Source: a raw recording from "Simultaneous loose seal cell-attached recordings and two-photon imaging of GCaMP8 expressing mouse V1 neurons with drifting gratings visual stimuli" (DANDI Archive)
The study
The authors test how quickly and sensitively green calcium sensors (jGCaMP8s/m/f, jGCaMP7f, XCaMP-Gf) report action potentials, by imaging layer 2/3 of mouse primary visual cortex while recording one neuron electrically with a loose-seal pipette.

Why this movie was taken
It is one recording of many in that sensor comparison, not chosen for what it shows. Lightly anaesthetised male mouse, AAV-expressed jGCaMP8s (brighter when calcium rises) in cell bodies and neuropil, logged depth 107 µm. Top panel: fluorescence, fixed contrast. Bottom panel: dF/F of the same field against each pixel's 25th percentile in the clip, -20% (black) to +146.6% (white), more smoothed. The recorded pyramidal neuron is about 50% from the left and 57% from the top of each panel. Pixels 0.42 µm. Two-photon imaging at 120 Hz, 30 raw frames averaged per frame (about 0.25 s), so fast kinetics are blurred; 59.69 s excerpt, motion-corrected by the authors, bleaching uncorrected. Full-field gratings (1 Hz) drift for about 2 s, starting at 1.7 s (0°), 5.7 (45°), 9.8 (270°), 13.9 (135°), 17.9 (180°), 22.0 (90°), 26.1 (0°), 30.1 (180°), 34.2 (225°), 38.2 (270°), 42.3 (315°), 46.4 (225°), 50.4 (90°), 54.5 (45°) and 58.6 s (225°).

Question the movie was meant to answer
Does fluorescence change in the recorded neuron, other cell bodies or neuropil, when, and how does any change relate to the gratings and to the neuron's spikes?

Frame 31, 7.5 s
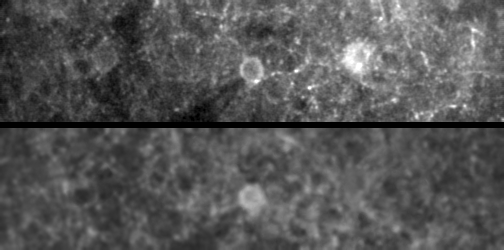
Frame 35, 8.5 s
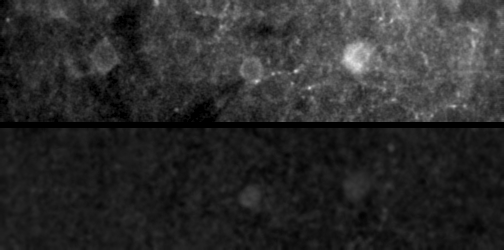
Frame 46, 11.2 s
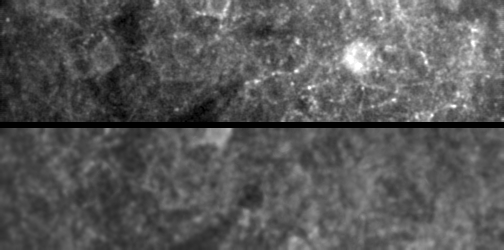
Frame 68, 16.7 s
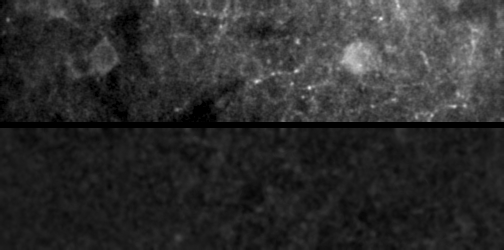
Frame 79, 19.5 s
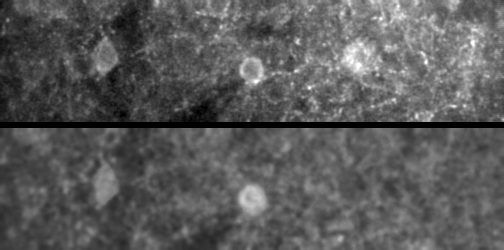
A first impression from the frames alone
The 'spontaneous' bursts crowd into the second before the next grating. Seen: between-grating events in the recorded cell appear at 9.0, 13.5, 17.5, 25.7, 41.5 and 50.2 s, about 0.8, 0.4, 0.4, 0.4, 0.8 and 0.2 s before the next onset. The 1.5-1.7 s burst also starts at or before onset. Only the 0.2, 24.5 and 33.2 s events fall 1 s or more before an onset. Onsets come about every 4.06 s with a gap of about 2 s, so a uniform process would use both halves of the gap equally. Inference: the cell may be recovering from suppression or adaptation after each grating, excitability may be entrained by the regular cadence, or something may appear on the screen before drift begins. The sample is small and events were picked by eye, so this is only suggestive. It matters because these bursts were used as evidence of purely spontaneous firing.

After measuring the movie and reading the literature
Late-gap bursts seen, but timing not beyond chance
In one minute of recording from one mouse visual cortex neuron, 7 of 9 bursts in the grey gaps between moving patterns fell in the second half of the gap, but the pipette spike counts alone do not show a reliable bias and the cause cannot be told from this excerpt.

The tests this claim most needs cannot be run here: exact spike times across the full session, jittered gaps and blank trials. The test nearest to them went against it. Using pipette counts alone, the late half of the gaps has 30 spikes and the early half 20, with 7 gaps leaning late and 5 early (p=0.52).

What is seen is one neuron over 14 gaps. By fluorescence, 7 of 9 gap bursts begin in the later half, 3.1-3.7 s after the previous onset. Whether that is unusual depends on counting: 7 of 7 large events (p=0.008), 7 of 9 (p=0.09) or 7 of 10 (p=0.17). The two small early events have as many pipette spikes in their second as one accepted late event. The first-onset burst named by the reader begins after onset in this cell; the bright soma at 1.5 s is a neighbour.

Several results favour a real bias. The seven starts span only 0.61 s (p=0.003, or 0.012 after allowing for response carry-over), and rotating activity inside gaps gives p=0.003-0.005. Shuffling burst intervals gives p=0.051. All were chosen after the pattern was seen. The effect shrinks with a shorter assumed decay, from a late share of 0.78 to 0.65, and nearly vanishes (0.51) with that decay if onset is moved by one averaged frame. Frame averaging, 1 s spike bins and deconvolution could therefore contribute, though not to the visible bursts themselves.

It does not repeat reliably: 0 of 5 other movies. The four other pyramidal cells have 15 early and 20 late events; two lean late by spikes, one is even, one leans early. They also fire in the supposedly quiet window after offset, so I make no general claim about a quiet period.

On cause, the Methods describe 2 s of uniform grey before every grating, and the average field signal is flat before onset and rises after it, against a hidden stimulus. A constant clock offset fits poorly, although in 4 of 15 trials the steepest field rise came before onset. Late activity does not predict the next response (p=0.42), which gives no support to anticipation. Rebound from suppression remains open: late bursts tend to follow weak responses (p=0.06), but the direction effect is not significant (p=0.27).

The nearest paper opened, PMC13496207, reports pre-stimulus ramps in awake mouse visual cortex and explains them as relaxation after the stimulus. PMC4537103 reports late rebound firing after brief flashes. Only an unconfirmed single-cell rebound after long gratings would be new. I found no gap-timing analysis in the source passages read. My view, at about 55%, is that this is small-sample clustering; mechanism is untested.

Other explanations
1. Recovery from post-grating suppression or a delayed rebound in this one cell (about 33%). For: tight late starts; published ramp-up and rebound firing. Late bursts tend to follow weak evoked responses (rho -0.51, p=0.06), which favours rebound from suppression over recovery from spike-driven fatigue; but 4 of 5 gaps after 90/135/270 degrees vs 3 of 9 others gives p=0.27. Against: pipette-only p=0.52.
2. Entrainment or anticipation of the cadence (about 5%). Needs jittered or omitted trials, not available. Against: late activity does not predict the next response (rho -0.24, p=0.42); no average field rise before onset. The light anaesthesia makes it less likely but does not exclude it.
3. Static pattern or luminance change before drift (about 4%). Against: Methods state 2 s of uniform mean-luminance grey before each grating; mean field signal is flat in the last second and rises 0.25-0.75 s after onset. No photodiode was available.
4. Clock offset (about 3%). Against: in 9 of 15 trials the steepest field rise is 0.34-0.79 s after onset. Measured the other way: in 4 of 15 it falls 0.41-0.81 s BEFORE onset (three coincide with the recorded cell's 9.0, 13.5 and 17.5 s bursts), and in 2 it is at 0.05 and 1.12 s. A constant offset does not fit, but a small one (0.25 s) would change the late share.

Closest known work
PMC13496207 (opened), nearest: awake mice, layer 2/3 visual cortex, repeated 0.2 s audiovisual stimuli with grey gaps; stimulus-inhibited neurons ramp up before the next stimulus, attributed to relaxation from the evoked state rather than prediction. Same: more activity late in the gap. Differs: awake, audiovisual, many neurons and trials; ours is one grating-activated cell with discrete bursts.
PMC4537103 (opened): late firing 0.4-2 s after brief grating flashes in awake mouse V1. Differs: the late LFP response was not evident for flashes over 200 ms; ours follow 2 s gratings under light anaesthesia.
PMC4224415 (opened): slow afterhyperpolarisation after 20 s current injection in ferret slices and cat in vivo; far longer time scale.
PMC3789212 (not opened, abstract): contrast adaptation in mouse V1.
Left as new: only an unconfirmed delayed rebound after long gratings in one cell.

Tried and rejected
Uniform-gap, circular-shift, within-gap rotation, interval-shuffle and sign-flip nulls; leaving out single gaps (late share 0.68-0.82); pipette-only count; neuropil coefficient 0-1, decay 0.5-1.0 s, onset shifts of up to one frame; dependence on the previous response; other ROIs; five other movies; clock; motion; saturation.
Other bright spots (automatic ROIs, not verified as cells): summed late share 0.51 in this field and 0.43-0.49 in the other five. Individual ROIs do lean late: 0.62, 0.63, 0.58 here, and up to 0.72 elsewhere; the recorded ROI in rec_15972139 has 0.65.
Processing: averaging 30 raw frames (0.25 s) and the 1 s spike bins can move events across the early/late line; deconvolution can empty the decaying post-offset period; the 60 s excerpt (7200 of 19520 raw frames) limits the sample. The 25th-percentile dF/F baseline does not set event times. These could create part of the effect but do not create the seven visible transients. A first motion test returned zero without a control and was replaced.

